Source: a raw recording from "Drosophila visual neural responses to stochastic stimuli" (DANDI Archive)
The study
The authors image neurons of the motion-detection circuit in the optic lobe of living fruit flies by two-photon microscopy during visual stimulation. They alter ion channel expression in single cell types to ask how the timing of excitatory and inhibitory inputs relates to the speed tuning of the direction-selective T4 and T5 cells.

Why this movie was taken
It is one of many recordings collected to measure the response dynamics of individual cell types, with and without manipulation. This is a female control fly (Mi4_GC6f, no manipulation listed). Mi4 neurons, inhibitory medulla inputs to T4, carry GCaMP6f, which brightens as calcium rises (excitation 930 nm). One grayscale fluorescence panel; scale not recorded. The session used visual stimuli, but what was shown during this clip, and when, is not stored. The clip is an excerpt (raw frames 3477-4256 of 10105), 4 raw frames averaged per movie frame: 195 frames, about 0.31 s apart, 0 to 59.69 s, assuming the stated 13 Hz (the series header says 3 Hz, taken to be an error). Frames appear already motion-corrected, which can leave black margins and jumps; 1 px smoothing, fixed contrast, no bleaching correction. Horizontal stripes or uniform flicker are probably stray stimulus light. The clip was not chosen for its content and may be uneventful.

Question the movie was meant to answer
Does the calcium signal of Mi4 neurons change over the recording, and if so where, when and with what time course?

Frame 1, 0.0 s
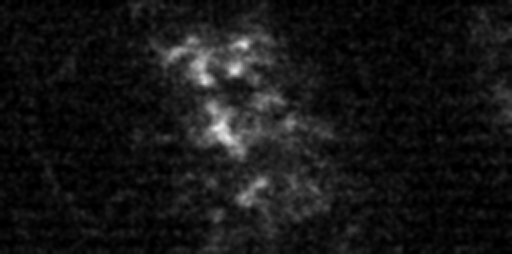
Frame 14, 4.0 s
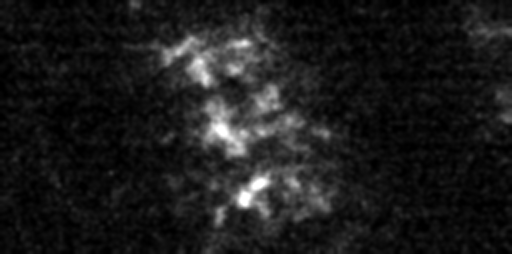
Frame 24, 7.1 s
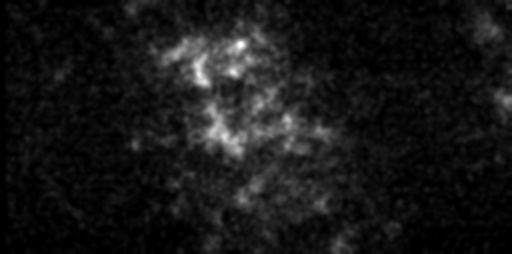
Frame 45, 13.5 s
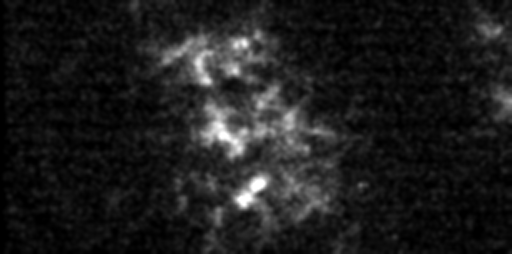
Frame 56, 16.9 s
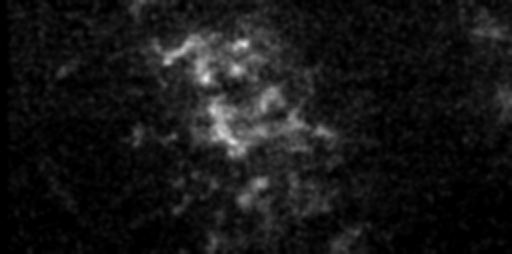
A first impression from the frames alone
One Mi4 arbor holds calcium high in steady light and loses it in irregular flicker of similar mean level. Seen: the pair is raised in all six fine-striped periods (for example 3.4, 13.5, 33.8, 42.5 and 52.6 s) and low in much of each coarse-flicker period (6.8, 16.9, 38.5 s). Per the notes, mean stray light is nearly equal in the two. Known: Mi4 is a slow ON cell with sustained calcium responses. Inference: a low-pass ON cell following mean light would not be expected to fall this far. Flicker may recruit lateral or feedback inhibition or reduce gain, or steady light may be locally brighter at this column's point in space. If inhibition is the cause, Mi4 output onto T4 would depend on light variance as well as mean.

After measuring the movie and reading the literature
Some Mi4 terminals quieten whenever the light flickers
In one fly, a few Mi4 nerve-ending sites lost about half of their calcium signal over 2-3 s each time apparently steady light turned to flicker, although average stray light was the same; one other fly shows this clearly, and the remaining flies are mixed, reversed or negative.

What would settle the cause comes first, because it is missing: no stimulus log, receptive fields or manipulation of inhibitory neurons is available, so the mechanism below is inference.

Mi4 is an inhibitory input to the motion detector T4, described as slow and tied to sustained light. It should follow mean light. In this clip some Mi4 endings do not. Stray light in dark tissue alternates every 5 s between fine regular stripes, which I take for steady grey, and coarse flicker, with equal mean (50.5 and 50.9). The named pair is higher in the striped half in 6 of 6 cycles. It climbs from about 410 to 900, then falls from about 880 to 400 within 2.5 s of flicker. Of 19 sites in the plane, 5 behave this way, 2 do the reverse and 12 show nothing significant. The change keeps its sign in both halves of the movie at all 7 significant sites. Saturation, movement and clipping are too small to cause it, and frame averaging cannot create it.

Smoothed light explains at most 4% of the pair's variance and the epoch about 60%. Within flicker the pair still leans towards brightening with light: firmly in the lower spot, only p=0.020 in the upper one under a stricter test. After flicker moments at least as bright as steady light it averages 0.82 against 1.26, with overlapping ranges.

Other flies narrow the claim. All five other movies have the 10-s cycle. Two of four other controls mostly rise in stripes, but mean light is matched in only one, 15982622 (8 up, 3 down of 17 sites). Control 15983326 and the cacophony-knockdown fly reverse (9 down, 0 up each), with somewhat brighter light in flicker. One control shows nothing. In three flies, then, following mean light is still possible.

Suppression recruited by flicker would fit the slow decline, the ON response and the mixed signs; I give it about 33%. Dimmer local light at these columns, or compression before Mi4, are near equals.

The nearest paper opened, PMC13211874, shows GABAergic C2 feedback onto L1, L5 and Mi1, with L5 the main Mi4 input, but does not record Mi4. What is left as new is the measured loss in flicker at equal mean stray light, in two flies. The source paper could not be opened, and two papers recalled from memory were not read. I score it as a solid observation with an unsettled cause and modest novelty.

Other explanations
(a) Local luminance or screen geometry: the stimulus at this column's point in space is dimmer on average in flicker than in grey. Stray light shows only the global total. FOR: sign varies with position and fly. AGAINST: the lower spot follows global light positively, and global means match. About 28%. 
(b) Static compression before Mi4 (equal mean light, lower mean compressed signal). FOR: simple, needs no inhibition, fits an ON cell. AGAINST: alone gives one sign, whereas two sites here and most locked sites in 15983326 are opposite; black level unknown, so not computable. About 22%. 
(c) Plain following of mean light. In this fly and 15982622 excluded for global light; in 15983326, 15983334 and 15983359 the sign agrees with mean light differences of about 5-9%, so it remains open there. Dark pixels may hold some tissue glow, making that agreement partly circular. For this fly about 4%. 
(d) The striped half is an unresolved periodic pattern, not constant light: about 5%. 
(e) State or behaviour change with flicker: about 5%. 
(f) Stray light, focus, motion or bleaching as main cause: about 2%. (g) Chance rhythm: about 1%.

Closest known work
NEAREST OPENED: PMC13211874. GABAergic C2/C3 respond to light and feed back onto L1, Mi1 and L5, L5 being the main Mi4 input; silencing C2 enlarges and slows Mi1 responses. Same: a feedback inhibition route acting on T4 inputs. Differs: Mi4 not recorded, no flicker versus steady comparison. LEFT AS NEW: a measured loss of Mi4 calcium in flicker at equal mean light, in two flies. 
PMC5737883 (opened): cites Mi4 as purely DC-sensitive. Same: sustained signal; differs: predicts tracking of mean light. 
PMC11450186 (opened): spatially pooled luminance divides Tm responses through wide-field cells and GluClalpha. Similar mechanism; differs: OFF pathway, luminance not variance. 
PMC8967382 (opened): L1 carries sustained luminance and transient contrast. Drive only. 
PMC8371135 (opened): Tm9/CT1 carry both polarities; other cells. 
PMC10620086 and PMC7655108 (opened): nothing relevant to Mi4 and flicker found. 
From memory only, unread: Matulis et al. 2020 (temporal contrast adaptation) and Drews et al. 2020 (contrast normalization in T4/T5 inputs); either may hold a closer Mi4 result. A guessed id, PMC7003801, was not available.

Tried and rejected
Circular-shift test uninformative, both series periodic (p about 0.45). Epochs from fine stripes alone gave spurious runs; replaced in a check. Lag-correlation ON/OFF test: pair z 2.2-2.4; in 15983359 it found 0 ON and 3 OFF of 22, disagreeing with 7 ON of 22 from the looser regression and 3 ON of 21 in the stricter one. ON strength against steady-light difference correlates 0.72 here and 0.63 in 15982622, but -0.64, -0.05, 0.23, -0.04 in the others, so no general rule. The looser regression used same-frame light; redone strictly lagged with row-local stray light, it cut ON sites from 7 to 3 of 19 here. Rejected: confined to one arbor; common to all Mi4; reversal caused by cacophony knockdown (a control also reverses). 
DATA HANDLING: four-frame averaging (0.31 s) removes fast flicker and can hide quick responses, but acts alike on both halves and cannot make a 2-3 s fall. Clipping at the display floor affects 6.8% of dark pixels in flicker and 4.2% in stripes, which can slightly overstate flicker light; less-clipped mid-dark pixels still give flicker no dimmer (79.6 vs 73.8), though these may include tissue glow. The 60-s excerpt covers 6 cycles and cannot exclude adaptation elsewhere in the session. Single-plane projection cannot separate overlapping cells.

